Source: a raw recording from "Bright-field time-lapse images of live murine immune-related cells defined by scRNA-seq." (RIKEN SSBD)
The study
The depositors filmed single live mouse cells, then isolated each with an automated cell picker and profiled it by single-cell RNA sequencing, which gave its type. One set covers three cell lines (T cell, leukemia, hematopoietic progenitor), the other primary blood CD4+ T, CD8+ T and B cells.

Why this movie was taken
It is one of many recordings pairing a cell's appearance over time with its sequenced type, and was not chosen for any event. This cell was assigned to the leukemia line; the lines were imaged as a mixture (inferred from the file name). Greyscale bright field, no fluorescent marker, one focal plane, 20x objective; brightness is optical contrast and depends on focus. 30 frames, 1 min apart, 0 to 29 min. The field is a 32 x 32 µm crop, enlarged 4x from 100 x 100 px (0.08 µm per pixel as shown), so fine texture is limited by the original sampling. The crop appears re-centred on the cell in each frame (inferred), so travel across the dish cannot be read. No treatment, stimulus or control is recorded; medium, temperature and substrate are unknown.

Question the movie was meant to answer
No specific question is recorded; what do the cell's outline, size and internal texture look like over 29 min, and do they change?

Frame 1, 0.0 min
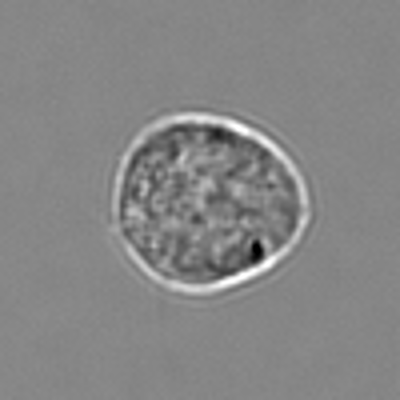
This is a single mouse leukemia-line cell, a blood-lineage cell that normally grows in suspension without firm attachment. Its shape reflects a balance: cortical actin and myosin under the membrane pull it toward a sphere, while local actin assembly or cortical weakening can push the edge out. Inside, such cells usually carry a large nucleus with a thin shell of cytoplasm holding mitochondria, vesicles and lipid droplets. Nothing is labelled, so contrast comes from refractive index and focus. The recording applies no known stimulus; it follows the cell's unprompted shape and internal movement for 29 min, to be paired with its transcriptome.

The cell now looks intact: its boundary is continuous and sharply refractile, and no blebs or fragments are visible, though this alone does not prove viability. It measures roughly 15 µm across, large enough for a growing, cycling blast. It is not quite round, with one blunt corner joined by flatter flanks, so the cortex is probably under uneven tension or the cell is weakly polarised. Granular texture fills the interior and no nuclear border can be resolved, nor condensed chromosomes or a furrow. One compact, strongly contrasting body lies beneath the membrane near that corner, possibly a lipid droplet or dense vesicle, and offers a landmark for internal movement.

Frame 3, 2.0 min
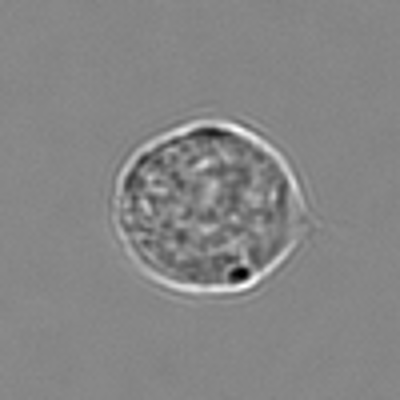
The cell first rounds up, then pushes out a pointed protrusion, so its shape is being actively remodelled within a minute. The earlier blunt corner relaxes into a near-oval by 1 min, probably as cortical tension evens out. By 2 min the same side has drawn out into a thin, clear wedge, with a faint thread just beyond its tip. Granular organelles stop at the wedge's base, as expected where a dense actin meshwork excludes them. Local actin assembly is therefore a likely driver. A pressure-driven bleb would also be clear, but usually starts as a smooth dome. The thread could be a filopodium, or a membrane tether or retraction fibre held by the dish, so this end cannot yet be called front or rear.

The dense body shifts about 2 µm, mostly in the second minute, staying beside the membrane. Cortical flow, cytoplasmic displacement or whole-cell rotation could each carry it.

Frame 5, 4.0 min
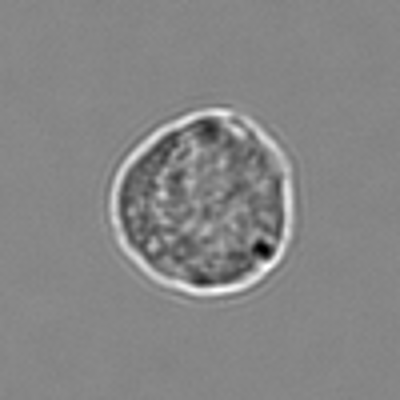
The cell has withdrawn its protrusion and returned to a compact, slightly polygonal shape, so the wedge was transient and did not become a lasting leading edge. Most of the retraction occurs by 3 min, leaving a blunt corner with a faint speck outside it, and by 4 min that side is nearly flat. The cell shortens along the former protrusion axis and broadens across it, as expected if cortical tension redistributes cytoplasm without much volume change. Actin disassembly with myosin contraction probably drives this. Release of a tether to the dish could look the same, and a bleb can also retract this quickly.

The dense body travels about 2.5 µm around the periphery toward the former protrusion, faster in the first minute. In that minute it moves about 15° around the cell's centre, while the granules inside turn only about 5° the same way, so rotation can explain only part of its movement; cortical flow or transport along the membrane fits better. A small, bright, slit-like feature now lies beneath the membrane on an adjacent flank, perhaps a shallow fold or new ruffle.

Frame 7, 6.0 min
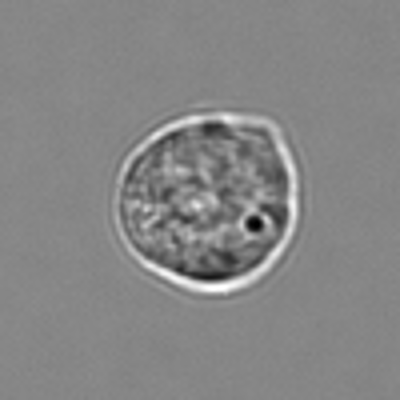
The cell pushes its edge out briefly at two new sites. The flank that carried the slit-like feature looks faint and interrupted at 5 min, then rises into a blunt corner by 6 min, so the slit was probably an early ruffle or a local change in the cortex. On the roughly opposite flank, a smooth, clear cap about 3 µm wide stands about 1.5 µm beyond the border at 5 min and is gone a minute later. A small bleb fits this cap: in a muscle stem cell, a bleb retracted over about 1 min (PMC4632591). A thin ruffle or passing debris could look similar. The corner is less granular than the cytoplasm behind it, which fits local actin assembly, though a bleb remains possible there too. Overall diameter barely changes, so the cell is redistributing its contents with little sign of swelling.

The dense body moves roughly 2 µm, at a similar rate in both minutes, and pulls away from the membrane. Its rounder outline and clear halo suit a refractile droplet or vesicle, but may partly reflect focus. This weakens my earlier preference for cortical flow. In the first minute the granules inside turn by no more than about 5° while the body moves about 1 µm inward, so it travels through the cytoplasm and is not simply carried by rotation. Local flow or organelle transport now seems likelier.

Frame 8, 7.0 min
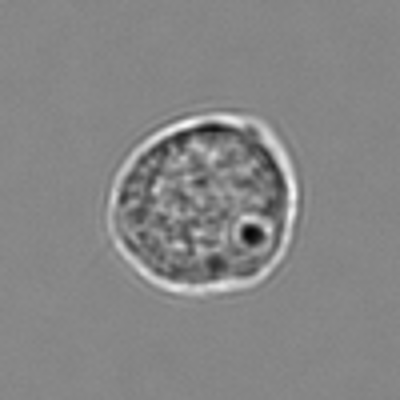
The cell is already drawing in the corner it raised a minute ago, so this second protrusion has also failed to become a stable front. The corner flattens into a low shoulder with a small, poorly granular pocket beneath it, while the granular cytoplasm next to it now ends in a smooth, rounded border. Probably the actin supporting the corner disassembled or cortical tension pulled it back; a small bleb being retracted remains possible. The opposite flank flattens and the side between bulges slightly, with little change in overall size, so the cortex seems to be redistributing cytoplasm as before.

The dense body moves about 0.8 µm away from the shrinking corner, close to its earlier pace. A fainter dark patch farther along may shift in the same circumferential sense, although its identity across the minute is uncertain. Shared cytoplasmic flow could explain both; the corner does not travel with them, which argues against simple whole-cell rotation. The body's larger outline and broader halo probably reflect a focal shift, not growth.

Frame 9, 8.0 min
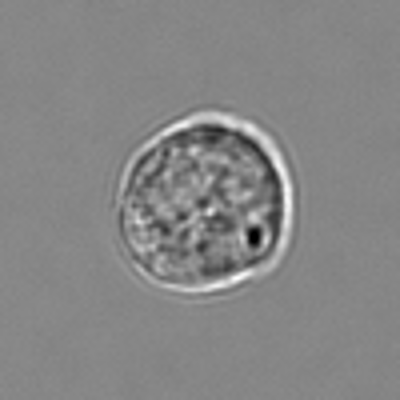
The cell finishes absorbing the failed corner: its shoulder and clear pocket are gone, leaving a smooth arc. A low, blunt bulge now forms at the edge beside the dense body. Its border is thick, pale and interrupted on one side, much as the earlier flank looked before rising into a corner, and granules stop short of it. Protrusive activity has probably moved to yet another site, through weak local actin assembly or a small cortical detachment, though one frame cannot show whether it will extend. The cell narrows by about 1 µm along one axis and hardly changes along the other. Cortical contraction could redistribute cytoplasm this way, perhaps making the cell taller; volume loss cannot be inferred from one plane.

The dense body nearly stops, moving about 0.3 µm, so whatever carried it is intermittent. Its narrower, elongated outline and smaller halo probably reflect focus or tilting. The fainter patch can no longer be matched confidently, which weakens my suggestion of a shared flow.

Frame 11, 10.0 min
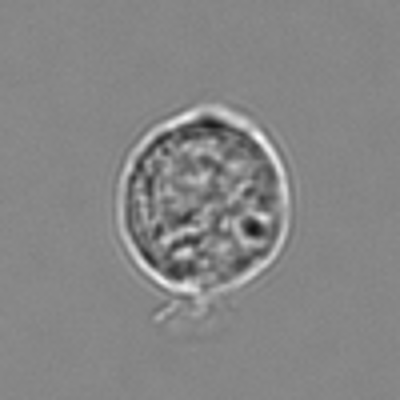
The cell now sends thin processes out from its surface, unlike the broad corners it made before. At 9 min it is polygonal with only a slight point here; by 10 min two short, bright strands emerge where the boundary is interrupted, and a very faint fan reaches about 4 µm beyond the body. This looks most like a thin ruffle or lamella with rib-like filopodia, probably built by actin assembly within a minute. Retraction fibres or attached debris remain possible, and the fan's smooth rim could be a bleb's. The opposite pole sharpens into a corner, so the cell may be briefly polarising along this axis, now slightly its longer one. The dark, granule-poor zone beneath that corner is not new: it has marked the same stretch of edge since 0 min, and may be a lasting structure or fixed optical shading.

The bulge beside the dense body is absorbed by 9 min, so that site did not develop. The body moves about 0.7 µm toward the edge, then 1.4 µm back. During the second step granules across the interior turn by about 20° in the same sense, so part of the cell's contents probably rotated or flowed with it. Band-like texture appears inside near the new processes, perhaps membrane folds or rearranged organelles, though focus also changed.

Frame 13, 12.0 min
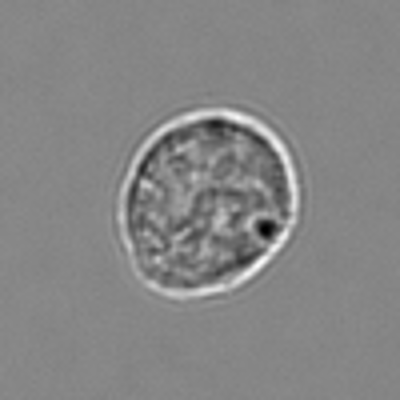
The cell takes back its thin processes and instead pushes granular cytoplasm toward that pole, so the fan and strands were short-lived. By 11 min both are gone, the neighbouring flank bulges and the long axis stretches to about 16 µm. Granules reach the bulge's faint rim, unlike the earlier granule-poor corners. Pressure-driven flow beneath a locally weakened cortex is therefore plausible; a thin, spread or tilted edge could also look faint. By 12 min this flank has a sharp border and remains as a blunt lobe, while the opposite corner rounds off. Cortical tension probably recovered there. The cell stays as elongated as at 11 min, about 16.3 by 14.5 µm, but its long axis swings by at least 20° to run through the lobe, so the asymmetry moves and does not fade.

The dense body moves about 0.6 µm and then 0.8 µm, ending against the membrane beside a newly flattened flank. Cortical flattening may bring the membrane to it as much as transport carries it outward. The band-like texture reorganises into a curved internal boundary, possibly a nuclear margin or groove, but focus prevents a firm identification.

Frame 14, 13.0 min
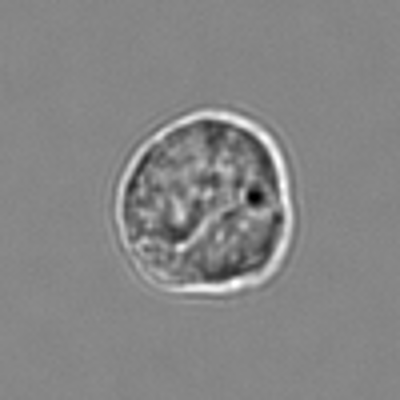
The cell rounds out the flank that was flattened a minute ago, and a sharp internal boundary now separates that region from the larger granular part. Shallow dents at both ends of the new bulge suggest uneven cortical tension, with cytoplasm probably pushed into it as the cortex there yields. Overall size falls only slightly, which one plane cannot distinguish from a change in height.

The boundary is a bright, oblique line about 6 µm long, reaching from near the lobe formed at 12 min almost to the dense body. It may develop from a short streak and the curved margin already present, so a surface fold, the edge of an overlapping lobe or a nuclear groove are all possible, and sharper focus may exaggerate it. It does not look like a division furrow: there is no opposed, equatorial ingression.

The dense body moves about 2.7 µm in this minute, its largest clear step so far, and leaves the membrane. Displacement by the bulging cytoplasm could explain this, though partial rotation or transport could too.

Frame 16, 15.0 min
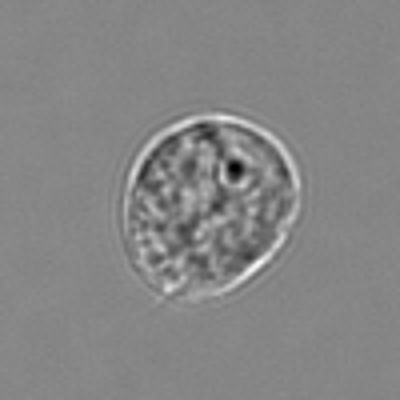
The cell smooths the flank that bulged at 13 min, then sends out a thin process near the lobe formed at 12 min. By 14 min the outline is nearly oval, except for a pale, thickened stretch of border on one flank; by 15 min this has become a shallow notch beside a flattened edge, probably a small ruffle or cortical fold. Near the old lobe, the rim becomes faint and a bright spot appears with a very faint thread beyond it. A filopodium or membrane tether fits; a retraction fibre or debris cannot be excluded. Overall size hardly changes.

The sharp internal boundary is gone by 14 min. Loss within a minute favours a transient surface fold or overlapping lobe over a lasting nuclear groove, although focus also shifted.

The dense body moves about 1.4 µm in each minute in a similar direction, ending farther from the membrane. Directed transport or cytoplasmic flow could sustain this, as could partial rotation. Its elongation at 14 min reverses, so tilt or focus is likelier than splitting.

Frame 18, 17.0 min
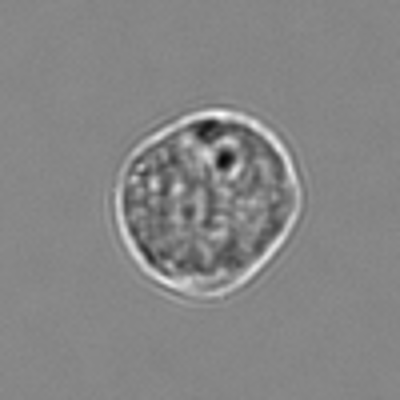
The cell activates the pole near its old lobe again, then withdraws there. By 16 min the thread is gone and the sharp border gives way to a faint, irregular edge about 5 µm wide, with granular material reaching it. By 17 min this edge is continuous and refractile, with a narrow, granule-poor band beneath it. A small ruffle or pressure-driven bulge, followed by cortical reassembly and contraction, probably explains this; an edge tilting through focus could mimic it. This pole also made the fan and lobe at 10 to 12 min, so it may stay protrusion-prone even though no front stabilises. The notch on the other flank smooths out by 16 min, and a blunt corner stands nearby by 17 min.

The dense body moves about 1.7 µm toward the membrane, then 1.3 µm back and sideways, weakening sustained directed transport. A very bright spot appears about 3 µm from it at 16 min only, possibly another droplet or vesicle passing through focus.

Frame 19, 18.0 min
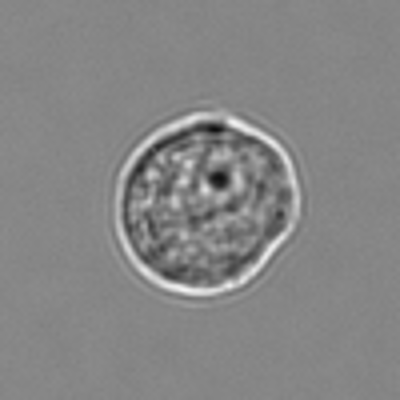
The cell draws in the flank between its old lobe and the blunt corner, turning a straight edge into a shallow concavity and leaving the corner as a broader, rounded lobe. Smooth, granule-poor cytoplasm lies behind the lobe's edge, so local cortical contraction may be squeezing fluid cytoplasm into it, or actin may be assembling there; a membrane fold is also possible. The indentation is one-sided and only about 0.1 µm deep, which argues against a division furrow. Meanwhile, the pole active at 16 to 17 min loses its granule-poor band and becomes a smooth, sharp arc, consistent with the recovery of cortical tension suggested earlier. The far side also rounds out and overall size barely changes, so this again looks like redistribution.

A small kink interrupts the border about 3 µm from the dense body's former position, perhaps a new fold or ruffle, though one frame cannot show whether it will grow. The body moves about 1.5 µm inward and leaves the dark zone at that edge behind. This zone has kept the same place since 0 min while the body travelled round to it and away again, so the body probably moves on its own and not by rigid rotation of the cell; if the zone is only optical shading, it gives no evidence either way.

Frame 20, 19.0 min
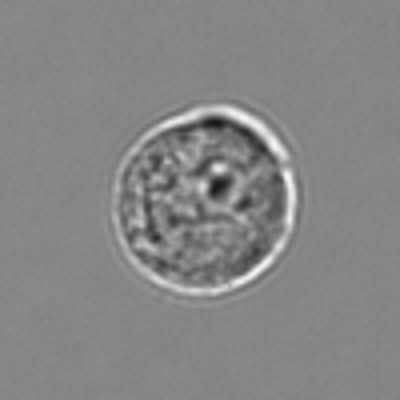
The cell relaxes the indentation beside its old lobe while pushing the edge out gently where the small kink lay. The concave flank becomes a smooth arc and the rounded lobe merges into it, so this indentation was transient, which further weakens any link to division. The former kink becomes a low, blunt bulge with a thick border. Cytoplasm displaced by the relaxing flank could fill it, or weak actin assembly could raise a ruffle. A narrow new break interrupts the border at the bulge's far end, perhaps the edge of a fold. It may not be the earlier kink, which lay about 6 µm away, and nothing leaks or extends through it. Overall diameter barely changes.

The dense body moves only about 0.5 µm, so its displacement slows again. It looks elongated, with a smaller dark body about 2 µm away; focus or newly visible organelles are likelier than splitting. A curved line now borders a smoother region, possibly the nuclear margin, though an internal membrane or fold could look similar.

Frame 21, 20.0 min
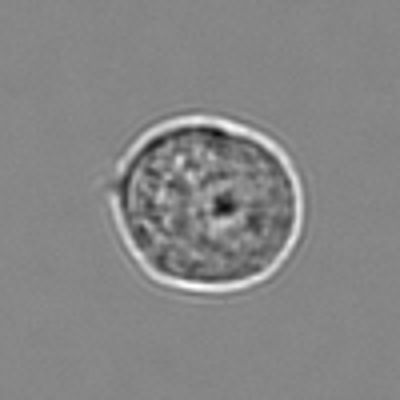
The cell absorbs the low bulge and starts a small protrusion or fold on the flank opposite the break seen at 19 min. That break closes within the minute, so it was probably a transient fold. At the new site the border is interrupted and its two ends are offset, with a faint wisp about 1.5 µm beyond. A narrow, granule-poor crescent lies beneath, lined by a faint inner contour. A small ruffle raised by actin assembly or a membrane lifting off its cortex would fit; a tether or debris is possible for the wisp. The cell lengthens by about 1 µm toward this site and shortens by a similar amount across it, so cytoplasm is again redistributed.

The dense body moves about 1.6 µm toward the centre, and a dark patch matching its smaller neighbour shifts similarly. Shared flow or partial rotation is plausible, though re-centring may contribute slightly. The body's bright flank switches sides and the curved line disappears, so focus or tilt changed; the nuclear-margin reading remains unconfirmed.

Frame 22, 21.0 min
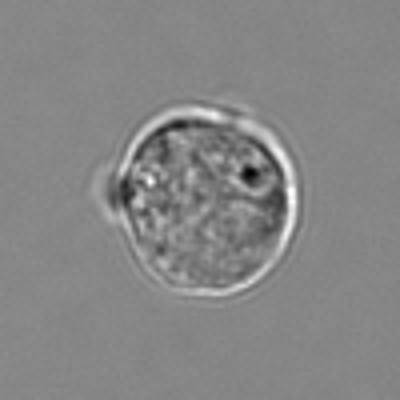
The cell develops the small site seen at 20 min into a clear protrusion: a low dome now stands about 2 µm beyond the main border, on a base 4 to 5 µm wide. Its smooth, faint rim and lack of visible granules make a pressure-driven bleb more plausible than the tether or debris I considered; a thin actin ruffle remains possible. Excluding the dome, the body shortens by about 1 µm along this axis and widens similarly across it, so cortical contraction may be pushing fluid cytoplasm outward. A second flank, which had a slight kink a minute ago, now has a broken border with a faint wisp beyond, perhaps another fold or ruffle.

The dense body moves about 3.3 µm away from the centre, its largest clear step yet, too far for re-centring to explain. A pale curved contour surrounds part of it and a dark band separates it from smoother cytoplasm, possibly marking a pocket or nuclear groove, though focus changed. Local flow, transport or partial rotation could carry it.

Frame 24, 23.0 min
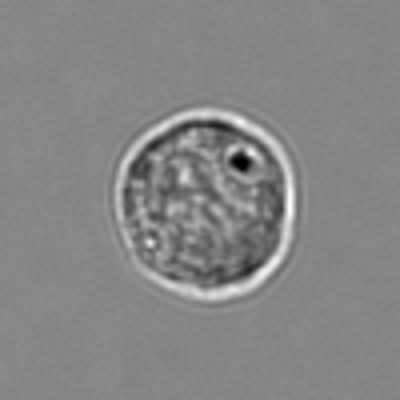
The cell takes back both edge irregularities within a minute and then rounds up. By 22 min the smooth dome is gone, leaving a continuous border, and only a trace of the wisp remains on the other flank. The dome lasted about two minutes from first sign to loss, which fits the bleb cycle known from other cells, in which actin and myosin reassemble beneath the lifted membrane and pull it back. A collapsing ruffle could look similar. At 22 min the cell is briefly angular, with a straight flank ending in a blunt corner. By 23 min that corner is rounded, leaving shallow scallops and a small dent, probably from slightly uneven cortical tension. Overall size stays within about 0.5 µm.

The dense body almost pauses, then moves about 1 µm. Its pale surround is visible again at 23 min while the dark band beside it is lost, so a vacuole-like pocket or optical halo now seems likelier than the nuclear groove I suggested. A bright spot near the opposite edge cannot be matched confidently to an earlier one.

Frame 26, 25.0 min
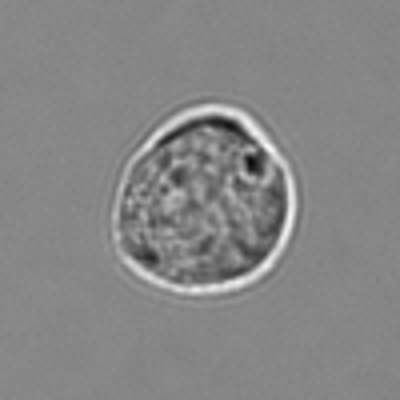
The cell loses its rounded form and raises a broad, shallow cap at the pole nearest the dense body. It first narrows by about 0.7 µm into an egg shape tapering toward that pole. By 25 min it is wider again, and flattened, slightly concave shoulders set off a cap about 10 µm across. The dark, granule-poor crescent along this pole broadens by about half in the same minute. It was there before the cap and was nearly as large beneath rounder outlines at 7 to 9 min, so it may be partly optical shading and does not by itself show fluid filling the cap. Contraction at the shoulders may still be squeezing cytoplasm under a more yielding cortex; a broad actin-filled protrusion could look similar. The shoulders lie close to the pole and nothing else suggests mitosis, so a division furrow is unlikely. The dent seen at 23 min smooths out.

The dense body moves about 1 µm toward the membrane, then almost stops as one shoulder flattens beside it, so the cortex probably closes much of the remaining gap. Its pale surround persists, supporting a pocket or optical halo. Near the opposite edge, the bright spot becomes a dark-and-bright pair and then perhaps a dark patch 1.5 µm away; one vesicle changing focus is possible, but the match is uncertain.

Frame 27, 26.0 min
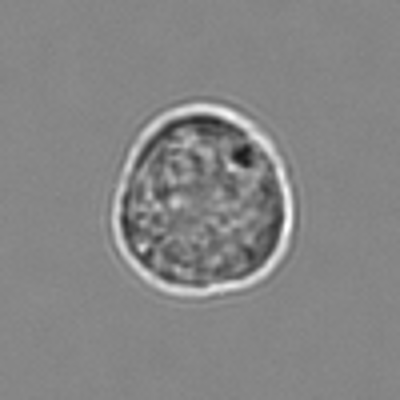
The cell relaxes the shoulders that set off its cap, so the cap merges into an egg-shaped outline instead of growing into a protrusion. The shoulder farther from the dense body fills out most, while the one beside it keeps only a slight kink. The cap's tip hardly moves, and the cell narrows by about 0.4 µm with its length nearly unchanged. Contraction at the shoulders has therefore probably eased, letting cytoplasm refill them. The granule-poor crescent becomes less sharply defined and extends along the refilled flank, consistent with fluid spreading beneath the cortex, though focus could contribute. A small notch now interrupts the opposite pole, probably a new membrane fold; it is far too shallow and local to suggest division.

The dense body moves about 1.2 µm toward the cap and slightly away from the membrane as its shoulder eases outward. Its pale surround shrinks to a bright spot on one side, which favours an optical halo over the pocket I suggested. Near the opposite edge, the dark-and-bright pair reappears, supporting one vesicle changing focus.

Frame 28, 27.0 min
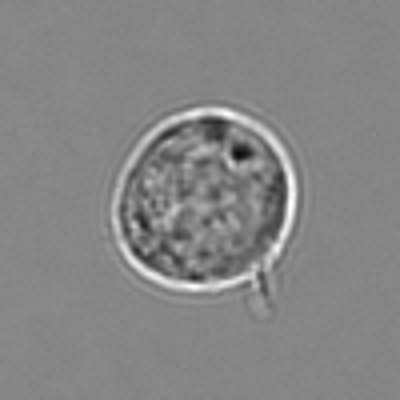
The cell rounds up and, within the minute, sends a thin process about 4 µm long from its lower flank, away from the dense body. The border opens at its base and both ends bend outward. The process is faint, lacks visible granules and has a dark line along it and a blunt tip, as expected of a narrow ruffle or folded sheet with an actin rib. At about 1.5 µm across, it looks too broad for a single filopodium. Such growth within a minute is compatible with actin assembly rates known from other cells. A tubular bleb, or a tether left as the cell shifts, remains possible because re-centring hides travel. The notch seen at 26 min has gone; it lay about 4 µm away, so it need not be the precursor.

The cell loses its egg shape, shortening by about 0.6 µm and widening by about 0.3 µm, so cortical tension has probably evened out. The cap's granule-poor crescent breaks up. The dense body moves only about 0.3 µm, while the likely vesicle pair across the cell shifts nearly 2 µm, arguing against rigid rotation if the match is right.

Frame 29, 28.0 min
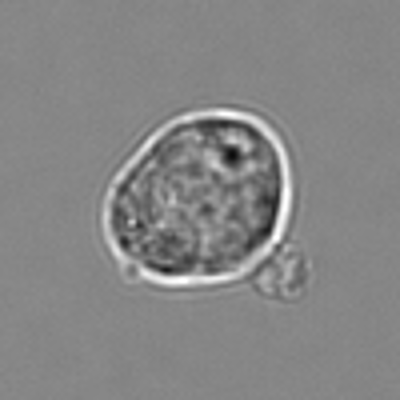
The cell turns its narrow process into a broad, folded outgrowth, its largest clear protrusion since the fan at 10 min. A mottled, lobed mass about 4.5 µm across now occupies that site, with faint scalloped edges and curved internal lines. A crumpled actin ruffle fits best, supporting the folded-sheet reading and making a simple tether unlikely. A cluster of small blebs is possible, as is outside debris, since the cell's border looks continuous beneath the mass. Apoptotic fragmentation is not indicated: the main body neither shrinks markedly nor breaks up.

The flank opposite the ruffle straightens and the cell elongates: it shortens by about 1 µm along the axis through the ruffle and lengthens by about 0.7 µm across it, going from nearly round to about 1.2 times longer than wide. Cortical tension is therefore uneven again, probably stronger along the ruffle's axis. Near the bulge at one end a round, pale structure about 1.5 µm wide interrupts the border, perhaps a small bleb or fold. The dense body moves about 0.7 µm toward the centre, whereas the likely vesicle pair shifts a similar distance toward the bulge, where cytoplasm may be flowing.

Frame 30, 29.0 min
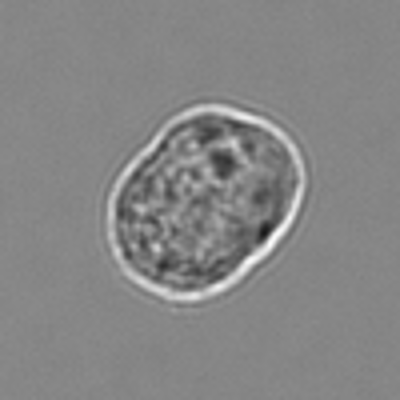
The cell clears its crumpled outgrowth within a minute and continues the elongation that began at 28 min, becoming faintly waisted. No trace of the mottled mass or the small pale structure remains, and the border is closed at both sites. Rapid ruffle collapse, with membrane and actin withdrawn into the cortex, probably explains this; loose debris drifting away could too. The long axis grows by about 1 µm while the width hardly changes, so the cell is now about 1.3 times longer than wide, its most elongated shape in the recording. Shallow dents, each only about 0.1 µm deep, now face each other across its middle, one near the former ruffle. Unlike earlier one-sided indentations, these could mark early cytokinesis. They are no deeper than the dent at 18 min that relaxed within a minute, and no separated chromosomes are visible, so uneven cortical contraction remains likelier.

Smoother cytoplasm fills the pole beyond the dense body, while granules crowd the opposite half, perhaps reflecting flow or nuclear position. The dense body moves about 0.9 µm and looks broader and paler, probably defocused. Over 29 min, the cell repeatedly protrudes and retracts with little net size change and no stable front.

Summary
A leukemia cell's shape reflects a balance between contractile actin-myosin cortex and local membrane extension by actin assembly or internal pressure. Here the molecules are inferred, because nothing is labelled. The cell repeatedly sent out edges and took them back. A clear wedge formed by 2 min and was gone by 4 min; a small, smooth cap stood out at 5 min only; a corner rose at 6 min and was absorbed by 8 min. A faint fan with strands appeared at 10 min, followed by a granular lobe at 11 to 12 min. A smooth, bleb-like dome peaked at 21 min and vanished by 22 min. A broad cap formed at 25 min, and a process became a crumpled, probably ruffled outgrowth at 27 to 28 min. Between these events the cell often rounded, as at 23 min, probably as cortical tension evened out. Inside, a dense droplet or vesicle moved in irregular steps. From 28 min the cell elongated and it ended faintly waisted, with no stable front, completed division or obvious breakup.

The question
The movie answers the descriptive question partly. The outline clearly changes: rounded-polygonal at 0 min, compact at 8 and 17 min, nearly round at 23 min, elongated with opposed dents at 29 min. Projected diameters, measured to the outer border, stay near 14 to 17 µm throughout, without sustained growth or shrinkage, but one focal plane cannot measure volume. The longest shape, about 17.4 by 14 µm, comes in the last frame. The interior stays granular while its pattern rearranges; focus changes prevent most texture changes from being assigned to organelles, and no nucleus is confirmed. A dark zone under one stretch of the edge keeps its place through nearly all the recording and could be a lasting structure or optical shading. Protrusions are best seen at 2, 10, 21 and 28 min. Causes, migration and links to the transcriptome remain unanswered. Lack of a stable front is not a fixed trait of this line: of three other leukemia-line cells in the set, two keep a tail or knob at one end while the other end ruffles, and a third does so until about 13 min, then rounds up.

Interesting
First, the cell seems to use more than one protrusion type: smooth bulges at 5 and 21 min and folded or fan-like sheets at 10 and 28 min. It may switch between pressure-driven blebs and actin-built ruffles; in T lymphocytes, partial loss of Arp2/3 replaces lamellipodia with blebs (PMC7028084). Confidence is moderate that the forms differ and low on mechanism. Membrane and F-actin reporters, with Arp2/3 or myosin inhibition, could test this.

Second, the dense body moves intermittently, up to about 3.4 µm in a minute, and reverses. Rigid rotation does not explain all of it: at 3 and 5 min the granules around it turn little while it moves 1 to 2 µm. At 10 min they turn by about 20° in its direction, so it is sometimes carried with the contents. Flow or motors could supply the rest. Confidence in movement is high until the last frame, where it is pale and another dark body lies by the membrane; identity and mechanism are uncertain. Lipid and lysosome dyes, fast 3D tracking and microtubule disruption would help.

Third, opposed dents, each about 0.1 µm deep, and a smoother pole appear at 29 min. Early cytokinesis is possible, but transient cortical contraction is likelier; confidence is low. Longer filming with DNA and myosin markers would distinguish them, and the paired transcriptome could be checked for cell-cycle genes.

